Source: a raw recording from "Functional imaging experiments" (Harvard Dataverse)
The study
The authors use two-photon imaging of one mushroom body output neuron type per fly (MBON03, MBON04 or MBON22) in 27 tethered flies, in five 5-min trials labelled alone, before, during, after-1h and after-2h. Flies were single- or group-housed; some were never given a second fly.

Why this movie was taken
It is one recording of many, epoch 4 of 5 from a single-housed fly never given a second fly (housing and condition inferred from the label "iso-alone"), 1 h after epoch 3. The fly's first trial is its control. The adult female is head-fixed on an air-supported ball; walking is not shown and there is no timed stimulus. Neurites of MBON22 (MBON-calyx) express GCaMP6s and tdTomato. Three panels show one field: top, GCaMP6s (green, calcium); middle, GCaMP6s dF/F, black (0 or less) to pale yellow (1 or more), F0 being each pixel's 20th percentile in this movie; bottom, tdTomato (magenta, calcium-insensitive). Single plane, 0.386 µm/pixel, orientation unknown; 300 frames, 1.00 s apart, 0 to 300.6 s from scan start, each a mean of 8 raw frames. Rigidly aligned on tdTomato and smoothed, with edges filled by reflection. Contrast is set per movie. Focal drift, deformation and bleaching are uncorrected, so changes shared with tdTomato may not be calcium. The authors excluded the first minute because laser onset appeared to affect fluorescence.

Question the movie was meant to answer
Does the GCaMP6s signal in MBON22 neurites change over 5 min in a fly kept alone, and if so when, where, and independently of tdTomato?

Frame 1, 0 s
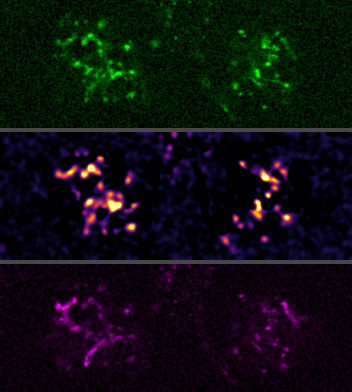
MBON22 is a mushroom body output neuron, one per hemisphere, whose dendrites branch in the calyx, the pedunculus and the lateral horn, while its axon ends on both sides of the brain in the crepine, the neuropil around the horizontal lobes (PMC4273437). Kenyon cells and the projection neurons that drive them are cholinergic (PMC6641838), so their activity could depolarize MBON22, let calcium in and brighten GCaMP6s; tdTomato fills the same neurites regardless of calcium. The movie does not say which arbors are shown. They are each only about 35 µm wide, with inner edges about 35 µm apart, which fits crepine axon terminals near the midline better than the more widely spaced calyces, though this is an inference. With no second fly and no timed stimulus, the recording probes ongoing activity.

At scan start many neurite segments and bouton-like swellings in both arbors reach half to full scale in dF/F, but this cannot yet be read as high calcium. tdTomato is strongest along a few smooth branches, whereas dF/F peaks in compact spots that are often dim in tdTomato. Local calcium could do that, but so could neurites that are seldom in the plane and so have a low F0. Laser onset could also have raised fluorescence on both sides.

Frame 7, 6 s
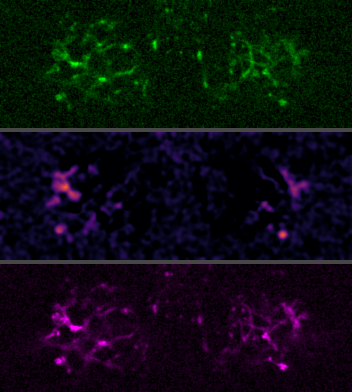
The brain most likely shifted along the imaging axis, so by 6 s the plane cuts a different part of each MBON22 arbor, and most of this change cannot be read as calcium. For the first 3 s the same neurites stay in view and their GCaMP6s falls by roughly a fifth to a third while tdTomato drops by only about a tenth; this could be a fall in calcium, but a similar early fall in another trial of this fly makes the laser-onset effect at least as likely. At 4-5 s both reporters dim together in both arbors, and at 6 s both show a new, finer mesh of branches. Calcium cannot rearrange the tdTomato-filled branches, and neurites do not regrow within a second. The other trials examined from this fly also have an unsteady plane in their first 8-30 s, so the start of scanning may provoke the movement, or the focus may still be settling.

What dF/F remains lies on the outer side of each arbor and in one swelling per side, where tdTomato is also strong, so it gives no clear evidence of local activity. The bright spots at 0 s may simply be neurites from a plane seldom visited, with a low F0.

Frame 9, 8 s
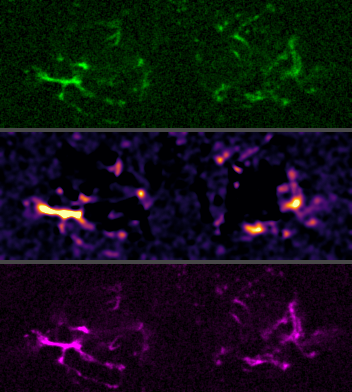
The brain most likely keeps moving through the imaging plane, so the apparent surge in MBON22 is mainly a thick neurite entering view, not a calcium transient. In one arbor, the fine mesh gives way by 7 s to a forked branch, and by 8 s its main stretch is at full scale in dF/F. tdTomato brightens along the same stretch, and the other arbor's outer branch and lower segment match it too. A calcium rise added to the movement cannot be excluded. The near-black centers of both arbors also need not mean inhibition, because tdTomato-filled branches have left those areas as well.

The match is imperfect: a spot at one arbor's inner edge is strong in dF/F but weak in tdTomato, while thin lower branches show the reverse. This could reflect local calcium, but a low F0 would do the same. The cause of the movement is unseen; body or proboscis movements are plausible.

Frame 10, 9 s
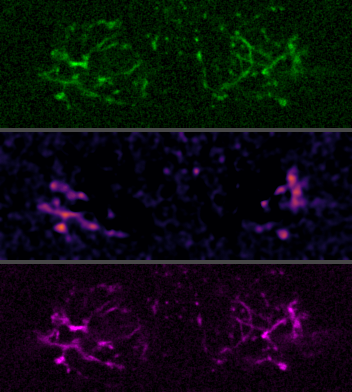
Renewed movement of the brain through the imaging plane most likely ends the apparent surge in MBON22, rather than calcium clearance. The thick branch that was at full scale in dF/F falls to about half scale, and its tdTomato dims and thins with it. GCaMP6s could lose some signal within a second, but a calcium fall would not dim tdTomato or bring other branches into view.

Fine neurites now cross the centers of both arbors in both reporters, yet dF/F there stays near zero. Their GCaMP6s is therefore at or below its own low level in this movie even though the neurites are in the plane. The dark centers at 8 s do not by themselves show inhibition, because neurites were missing then, but here missing neurites cannot explain the darkness: central calcium, or the indicator's brightness just after laser onset, is low. Inhibition and mere lack of drive cannot be told apart.

The remaining dF/F follows tdTomato-filled outer branches and lower swellings. The inner-edge spot, the best candidate for local calcium at 8 s, has vanished as the plane changed, so it remains unproven.

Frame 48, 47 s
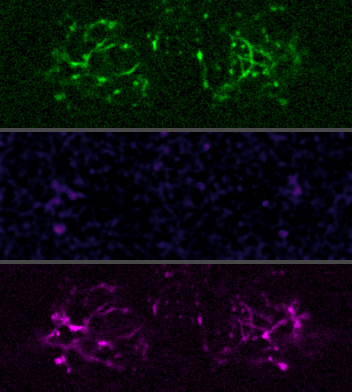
Calcium falls in the outer MBON22 branches of both hemispheres while it rises in the central neurites, the first changes here that movement does not readily explain. With the brain roughly settled, outer dF/F dips after 13 s, recovers to a plateau at 28-34 s, eases, and then drops between 44 and 47 s. GCaMP6s relative to tdTomato ends about a quarter to a third below the plateau, while tdTomato in the outer swellings and forks is unchanged. A one-second displacement at 45 s interrupts the fall, but the low level persists after the plane has returned. The decline outlasts the typical decay of GCaMP6s, so it suggests waning drive or excitability, perhaps with arousal or walking, rather than clearance after one burst.

The central neurites change the other way. Between 21 and 25 s, just after a brief displacement, they brighten by about a third in one arbor and about a half in the other relative to tdTomato, and they stay brighter. Their dF/F barely shows this, because they are still near or below their own low level. The rise argues against general bleaching; it could be calcium, or slow recovery from laser onset. Outer branches do not make the same step, so the two sets of neurites appear to be regulated separately.

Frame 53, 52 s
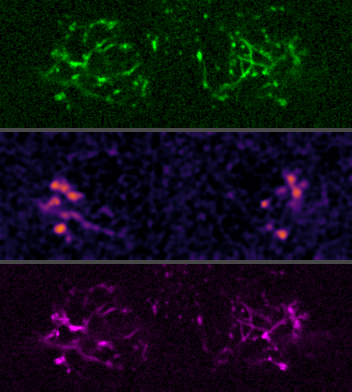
Calcium rebounds in the outer MBON22 branches of both hemispheres, the clearest calcium rise so far. Their GCaMP6s climbs by about 40-50% relative to tdTomato, mostly between 48 and 50 s, pauses at 51 s and reaches its highest level at 52 s, with dF/F at half to two-thirds of full scale; one arbor's long lower branch also becomes distinct. tdTomato shows the same branches without matching brightening, so movement is a poor explanation.

The recovery shows that the preceding decline was reversible and not bleaching; drive to these branches seems to fluctuate rather than simply wane. The near-synchrony across hemispheres could mean shared input or a common state, but it has a simpler candidate: each MBON22 sends its axon to both sides (PMC4273437), so if these are its terminals, one cell's activity would light both arbors. The stepwise climb would fit repeated bouts of activity, with GCaMP6s summing them.

Central neurites barely change, so the signal is regional. They may receive different input, or belong to another cell labelled by the driver; their higher GCaMP6s relative to tdTomato is compatible with either.

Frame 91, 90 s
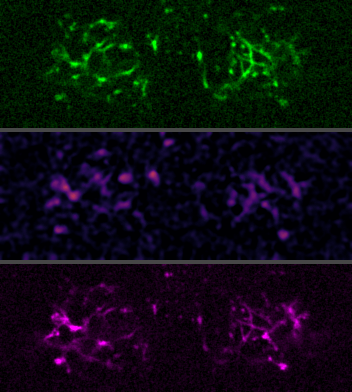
Calcium in the outer MBON22 branches keeps fluctuating in both hemispheres. GCaMP6s relative to tdTomato falls by about a quarter by 57 s, partly recovers at 60-66 s, dips again near 69 s, and climbs to a peak at 79 s that slightly exceeds the one at 52 s. It then loses about a fifth within 2 s and stays at an intermediate level until 90 s. tdTomato in the main outer swellings hardly changes, so movement does not readily explain this repeated rise and fall. The quick drop after the peak fits GCaMP6s decay after a burst, while cycles of 10-20 s suggest slowly varying shared drive or state, although no behavior is visible to link to it.

The central neurites do something different: their GCaMP6s climbs gradually by another 15-25% relative to tdTomato in both arbors, and by 90 s it shows as a clear dF/F rise. Compact spots nearer the midline are weaker evidence, since they also strengthen in tdTomato. The central rise continues through both the outer rise and the outer fall, so it does not simply mirror them. A calcium rise is plausible, slow recovery from laser onset is also possible, and either way separate inputs or a second labelled cell type would account for the independence.

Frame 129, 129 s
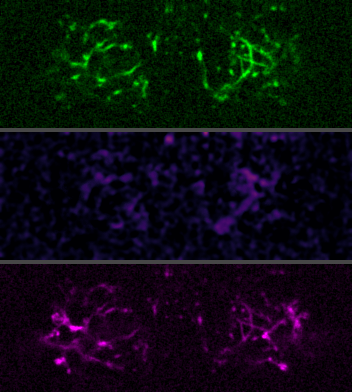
Calcium in the outer MBON22 branches continues to wane in both hemispheres. It dips at 96-98 s, partly recovers at 99-100 s, is low by 110 s and lower still at 115-117 s. A weak recovery between 119 and 127 s fades, and dF/F is almost absent again at 129 s. Their tdTomato-filled swellings and forks keep the same brightness throughout, so loss from the plane is a poor explanation. The strong rebounds seen earlier are missing here; shared drive or excitability is probably low, though no behavior is visible to explain it.

The central neurites do not follow. Their GCaMP6s relative to tdTomato stays at the level reached by about 90 s, while that of the outer branches falls by nearly a third. Their brief dF/F dips near 109 and 114 s come with dimmer tdTomato, so these look like small focal shifts rather than calcium, and the same compact spots return afterward. Because the central neurites keep their GCaMP6s, general bleaching cannot explain the outer decline. The outer and central neurites therefore still appear to be driven separately, or to belong to different cells.

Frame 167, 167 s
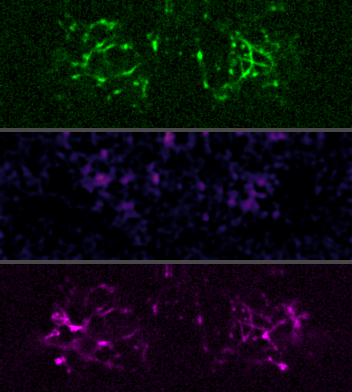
Calcium in the outer MBON22 branches sinks further in both hemispheres, prolonging the quiet state that began near 110 s to almost a minute. GCaMP6s relative to tdTomato reaches little more than half its level at 60-80 s, interrupted only by small shared bumps at 138-139 and 162-164 s. dF/F is near zero for most of this time and cannot show the late part of the fall, because it is cut off at each pixel's low level. The tdTomato-filled swellings and forks remain bright, so the branches are still in plane. The two arbors keep changing together even at this low level, which fits common drive or the same axons reaching both sides. Shared drive or excitability probably remains low.

The central neurites hold their GCaMP6s steady relative to tdTomato, so slow bleaching of the indicator is a poor explanation for the outer fall. Their dF/F only fluctuates: weak at 135 s, stronger from 142 to 154 s, weak at 161 s and partly back at 167 s. These are the same compact spots as at 90 and 116 s. At 165 s the plane also shifts for about a second, which favors recurring slight focal shifts over local activity.

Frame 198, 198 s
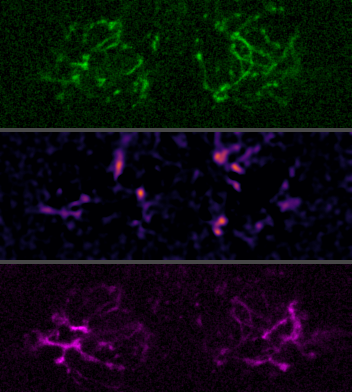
Brief movements of the brain through the imaging plane most likely explain the new bright spots, so they are not good evidence that MBON22 became active. The plane shifts for a second at 183 s, for about two at 188-189 s and again at 197-198 s, returning to normal in between. Spots appear each time at one arbor's lower inner loop and elsewhere. At 198 s, the largest shift, tdTomato also changes shape: a small ring and a lower branch emerge in one arbor, a long fork sharpens in the other, and many central neurites thin in both reporters. The strongest dF/F spots overlie neurites newly visible in tdTomato, and their usual absence from the plane would give them a low F0.

The informative moments lie between the shifts, when the plane nearly matches that at 167 s. Outer GCaMP6s stays at its lowest level until 196 s despite bright tdTomato, so the quiet state continues. Central dF/F looks weak at 177 and 193 s, but central GCaMP6s relative to tdTomato is unchanged, so this does not show a fall in activity there. The fork entering at 198 s doubles in tdTomato while its GCaMP6s rises much less, which argues against a calcium rebound at that moment.

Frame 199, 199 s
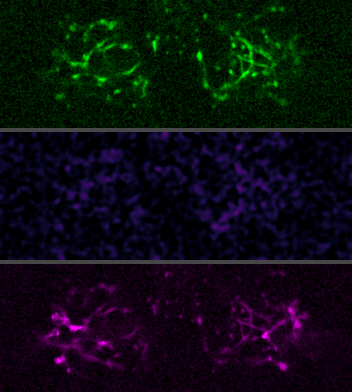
The brain most likely moves back toward its usual depth, so the 198 s spots vanish because their neurites leave the plane, not because MBON22 clears a burst of calcium. In both arbors the spots fall from well above baseline to near zero within a second. The tdTomato-filled ring and long fork give way at the same time to the familiar compact outer swellings and crossing central branches. GCaMP6s usually fades more slowly than this, and a calcium fall would not rearrange tdTomato. This rapid return supports the movement reading at 198 s.

With the usual neurites back in view, calcium in the outer branches is probably already starting to rise. Their GCaMP6s relative to tdTomato is about 35-45% above its level at 196 s in both hemispheres, in a plane that matches closely. dF/F hides most of this: it is only about a tenth of scale, because the branches are just emerging from below their low level, and a faint dF/F spread across neurite-free areas masks it. One frame could mislead, but the agreement of both sides favors a real onset. The central branches are sharp in both reporters and keep their usual GCaMP6s, so they do not share the change.

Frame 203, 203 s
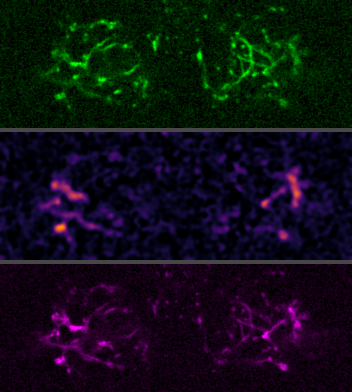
Calcium rises in the outer MBON22 branches of both hemispheres, ending the quiet state that began near 110 s. The climb is already under way at 199 s, is plain in dF/F in the outer swellings by 200 s and continues to 203 s, when dF/F is half to two-thirds of scale, similar to the 52 s rebound. GCaMP6s relative to tdTomato roughly doubles in about 7 s. tdTomato keeps nearly the same pattern and brightness there, so movement is a poor explanation. The long lower branch of one arbor also brightens in GCaMP6s, with little change in tdTomato.

The return to the level of 60-80 s shows that bleaching did not cause the long quiet period. A steady climb over several seconds suggests drive that GCaMP6s sums. It starts within about a second of the 198 s displacement, so a body movement or arousal change could underlie both, but the displacements at 183 and 188 s had no comparable outer rise.

The central neurites keep nearly the same GCaMP6s as before, apart from a slight increase in one arbor. The outer branches thus recover largely alone, which sharpens the regional difference without separating distinct inputs from a second labelled cell.

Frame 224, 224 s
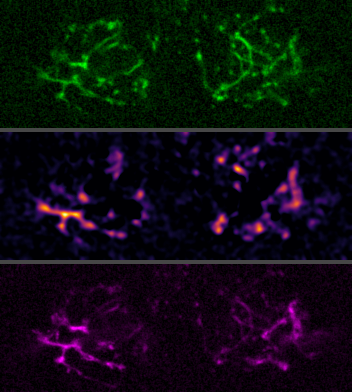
Movement of the brain through the imaging plane most likely produces the bright pattern at 224 s, on top of a calcium elevation in the outer MBON22 branches that has lasted since about 200 s. In one arbor a forked lower branch reaches nearly full dF/F as its tdTomato doubles and the usual outer swellings dim; new spots in the other arbor also accompany rearranged neurites. A smaller displacement at 213 s gave a weaker version of the same pattern. The fork has the same GCaMP6s relative to tdTomato both times, so the stronger dF/F at 224 s needs no extra calcium. When the same fork came into view at 198 s, however, it had only about half as much GCaMP6s for its tdTomato, so calcium really is higher now than at the end of the quiet state.

With the usual plane in view, outer dF/F drops by nearly half at 207 s, stays moderate until 211 s, then rebuilds in both hemispheres to a peak near 220 s. Even the 207 s trough lies far above the quiet level, so drive appears to have continued while fluctuating, rather than coming as one short burst. The dark centers at 224 s reflect displaced neurites, not inhibition.

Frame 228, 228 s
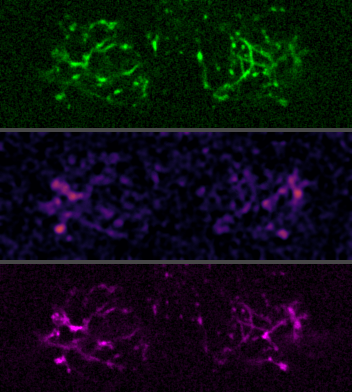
The brain most likely drifts back toward its usual depth, removing most of the bright pattern in MBON22 and leaving a moderate calcium elevation in the outer branches. The spots along the inner side of one arbor peak at 225 s, then fade as central neurites return in both reporters by 227-228 s. The other arbor's fork loses dF/F and tdTomato together. The return takes about 3 s, against one second at 199 s, a speed that alone could be mistaken for GCaMP6s decay.

The outer branches hold their GCaMP6s relative to tdTomato through the displacement, so calcium there probably changed little while the plane was shifted. A real, modest decline comes at its end: the ratio falls by about a tenth to a sixth between 226 and 228 s in both hemispheres. At 228 s the familiar outer swellings are bright in tdTomato, and their dF/F is at a third to a half of scale, slightly below that at 221 s and still far above the quiet state. Central dF/F is weak and its ratio has hardly changed, so a change in activity there remains unproven.

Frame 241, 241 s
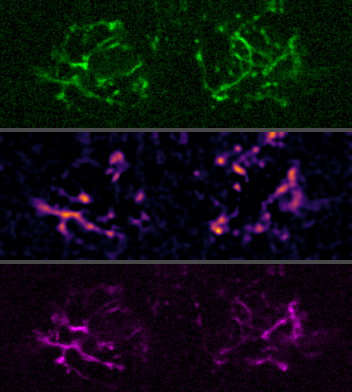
Calcium in the outer MBON22 branches most likely stays moderately elevated in both hemispheres until about 239 s, and then another movement of the brain obscures it. From 228 to 239 s their dF/F holds at about a third to a half of scale, with a mild, shared dip at 232-233 s and a recovery by 236 s, while the tdTomato-filled swellings and forks keep nearly the same shape and brightness. A plateau of about 11 s outlasts the typical decay of GCaMP6s after one burst, so repeated or continuous drive is likely. Central neurites show no lasting rise.

The stronger pattern at 241 s is poor evidence of further activation. A lower fork brightens in both reporters in one arbor, slightly less in GCaMP6s than in tdTomato, while the usual upper outer swelling dims. The other arbor's outer fork sharpens in tdTomato, and its inner spots appear as nearby neurites rearrange. The fork recalls 213 and 224 s, suggesting a repeated displacement, perhaps from a recurring body or proboscis movement.

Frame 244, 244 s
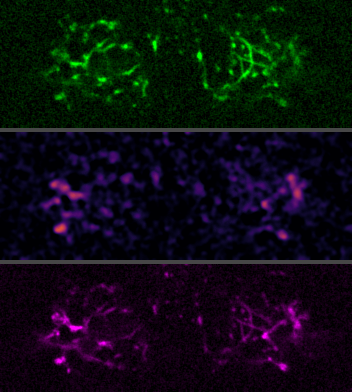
The brain most likely drifts back toward its usual depth between 241 and 244 s, so the spots along one arbor's inner side and the other arbor's lower fork fade mainly because MBON22 neurites leave the plane. The fork dims in both reporters, while the usual upper outer swelling returns in tdTomato and crossing central branches sharpen in both. The return is stepwise over about 3 s, as at 225-228 s, so its pace alone could again pass for GCaMP6s decay.

With the familiar plane back, the outer swellings in both hemispheres still sit at about two-fifths to half of scale, and their GCaMP6s relative to tdTomato equals that at 239 s. During the movement it dipped only slightly. Calcium there is therefore probably still elevated, much as before, which fits continuing shared drive. Central branches and midline spots show a faint dF/F rise that exceeds the neurite-free background, but GCaMP6s relative to tdTomato in the central branches is only a few percent above its level at 239 s, and the midline spots also strengthen in tdTomato, so new central activity remains unproven.

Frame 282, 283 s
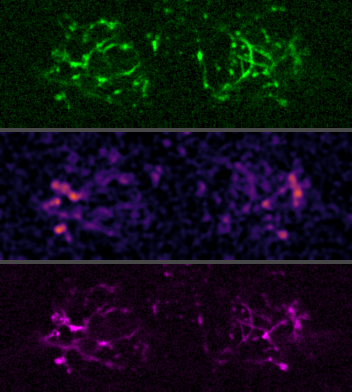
Calcium in the outer MBON22 branches keeps fluctuating in both hemispheres, but around a raised level, without the near-silence of 110-198 s. GCaMP6s eases at 249 s, recovers by 254 s, sinks to a trough between 257 and 263 s with dF/F near a third of scale or below, and rebounds at 269-270 s to about half to two-thirds. dF/F dips again at 272-274 s, when part of the loss is shared with tdTomato, and is back near half scale or slightly above by 283 s. The same swellings and forks stay bright in tdTomato over the main swings, so movement is a poor explanation for them. Their shared timing fits common drive, a common state or the same axons reaching both arbors, and the recoveries argue against progressive bleaching. No behavior is visible to identify the source.

The central neurites gain a little. From about 246 s their GCaMP6s relative to tdTomato runs about 5% above its level at 214-239 s in both arbors and stays there to 283 s. Their dF/F is clearly above that in neurite-free areas. It stands out at 257 s, when the outer branches weaken, but the gain is not confined to that moment. A small, lasting central calcium rise is plausible; so slight a change could also come from a focal shift or slow indicator drift.

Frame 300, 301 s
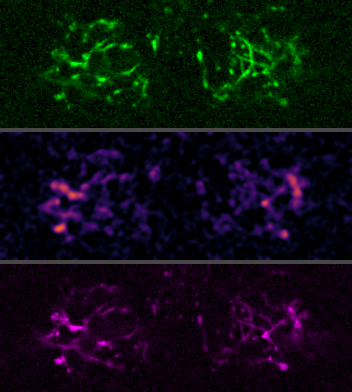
Calcium in the outer MBON22 branches stays raised in both hemispheres to the end of the trial. Outer dF/F dips at 286 s to about a third to a half of scale, recovers by 289 s, and holds at half to two-thirds from 295 to 301 s, while the same tdTomato-filled swellings and forks remain in view. Relative to tdTomato, outer GCaMP6s now runs about 15% above its level at 60-80 s. Continued or repeated shared drive best explains this.

The pattern at 292 s is most likely another brief displacement: spots appear along one arbor's inner side as central branches thin or shift in both reporters, and the usual pattern is back by 295 s. Central GCaMP6s is strongest at 288-291 s, partly before the plane shifts, so a small calcium rise may contribute, and it then eases slightly. At 301 s a weak dF/F still follows the central branches above a dark background, much as at 283 s.

Over the trial, outer calcium fluctuates, falls quiet from about 110 to 198 s and then recovers, largely independently of tdTomato, while the central neurites brighten mainly in the first 90 s and ignore the quiet state. Without a second fly, the outer changes point to changing internal state or self-generated behavior, neither of which is visible here.

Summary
MBON22 has dendrites in the calyx, pedunculus and lateral horn, and its axon ends on both sides in the crepine (PMC4273437). The two small arbors, about 35 µm apart near the midline, are more likely these terminals than the calyces, though the movie does not prove it. Until about 9 s, an unsteady plane dominated, so the strong initial dF/F is not secure evidence of activity. With the usual plane in view, calcium in the outer branches of both arbors fell by 47 s, rebounded at 52 s, peaked again at 79 s, then waned. From about 110 to 198 s it was low, with small bumps, and GCaMP6s relative to tdTomato sank to little more than half its level at 60-80 s. It began to rise at 199 s, roughly doubled by 203 s, dipped by about a fifth at 207 s and then fluctuated around a raised level to 301 s. Central neurites behaved differently: their GCaMP6s climbed during the first 90 s, held steady through the outer quiet state, and gained only slightly later. Brief displacements, among them 183, 188, 198, 213, 224, 241 and 292 s, produced bright spots that mostly reflect neurites entering the plane.

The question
Yes for the outer branches of both arbors, largely independently of tdTomato. Matched planes give the best evidence: relative to tdTomato, outer GCaMP6s is low at 167 and 196 s and about twice as high at 203 s and 301 s, while tdTomato there stays within a few percent. Bleaching cannot explain a loss that the central neurites do not share and that reverses within seconds. The 47-52 s rebound agrees but lies in the first minute, which the authors excluded. Central neurites also changed, but their early climb may include slow recovery from laser onset: a similar slow climb occurs in this fly's next trial. The dF/F patterns at 0-8, 198, 224 and 241 s mainly report movement. One fly cannot show whether isolation causes the fluctuations, and nothing here identifies their trigger.

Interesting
First, outer and central neurites differ: the outer branches lose almost half their GCaMP6s and regain it while the central ones hardly change. They could receive different inputs or belong to different cells. I am confident of the difference, not its cause. Single-cell labelling with volumetric imaging would test this.

Second, both arbors follow nearly the same time course, in this trial and in three others from this fly. Common input or arousal could do this (in other flies, walking raises activity across the brain, PMC10168698), but so could one axon supplying both sides. Labelling or silencing MBON22 on one side only would separate these. The long quiet state is unusual: the longest comparable outer low in the other three trials lasted about 20 s. Its cause is a guess; ball tracking and Kenyon-cell imaging would help.

Third, the outer rise begins within about a second of the 198 s displacement. A body or proboscis movement, or a state change, could underlie both. Confidence is low, because displacements at 183 and 188 s had no such rise. Filming the fly and aligning calcium to many movements would test it.

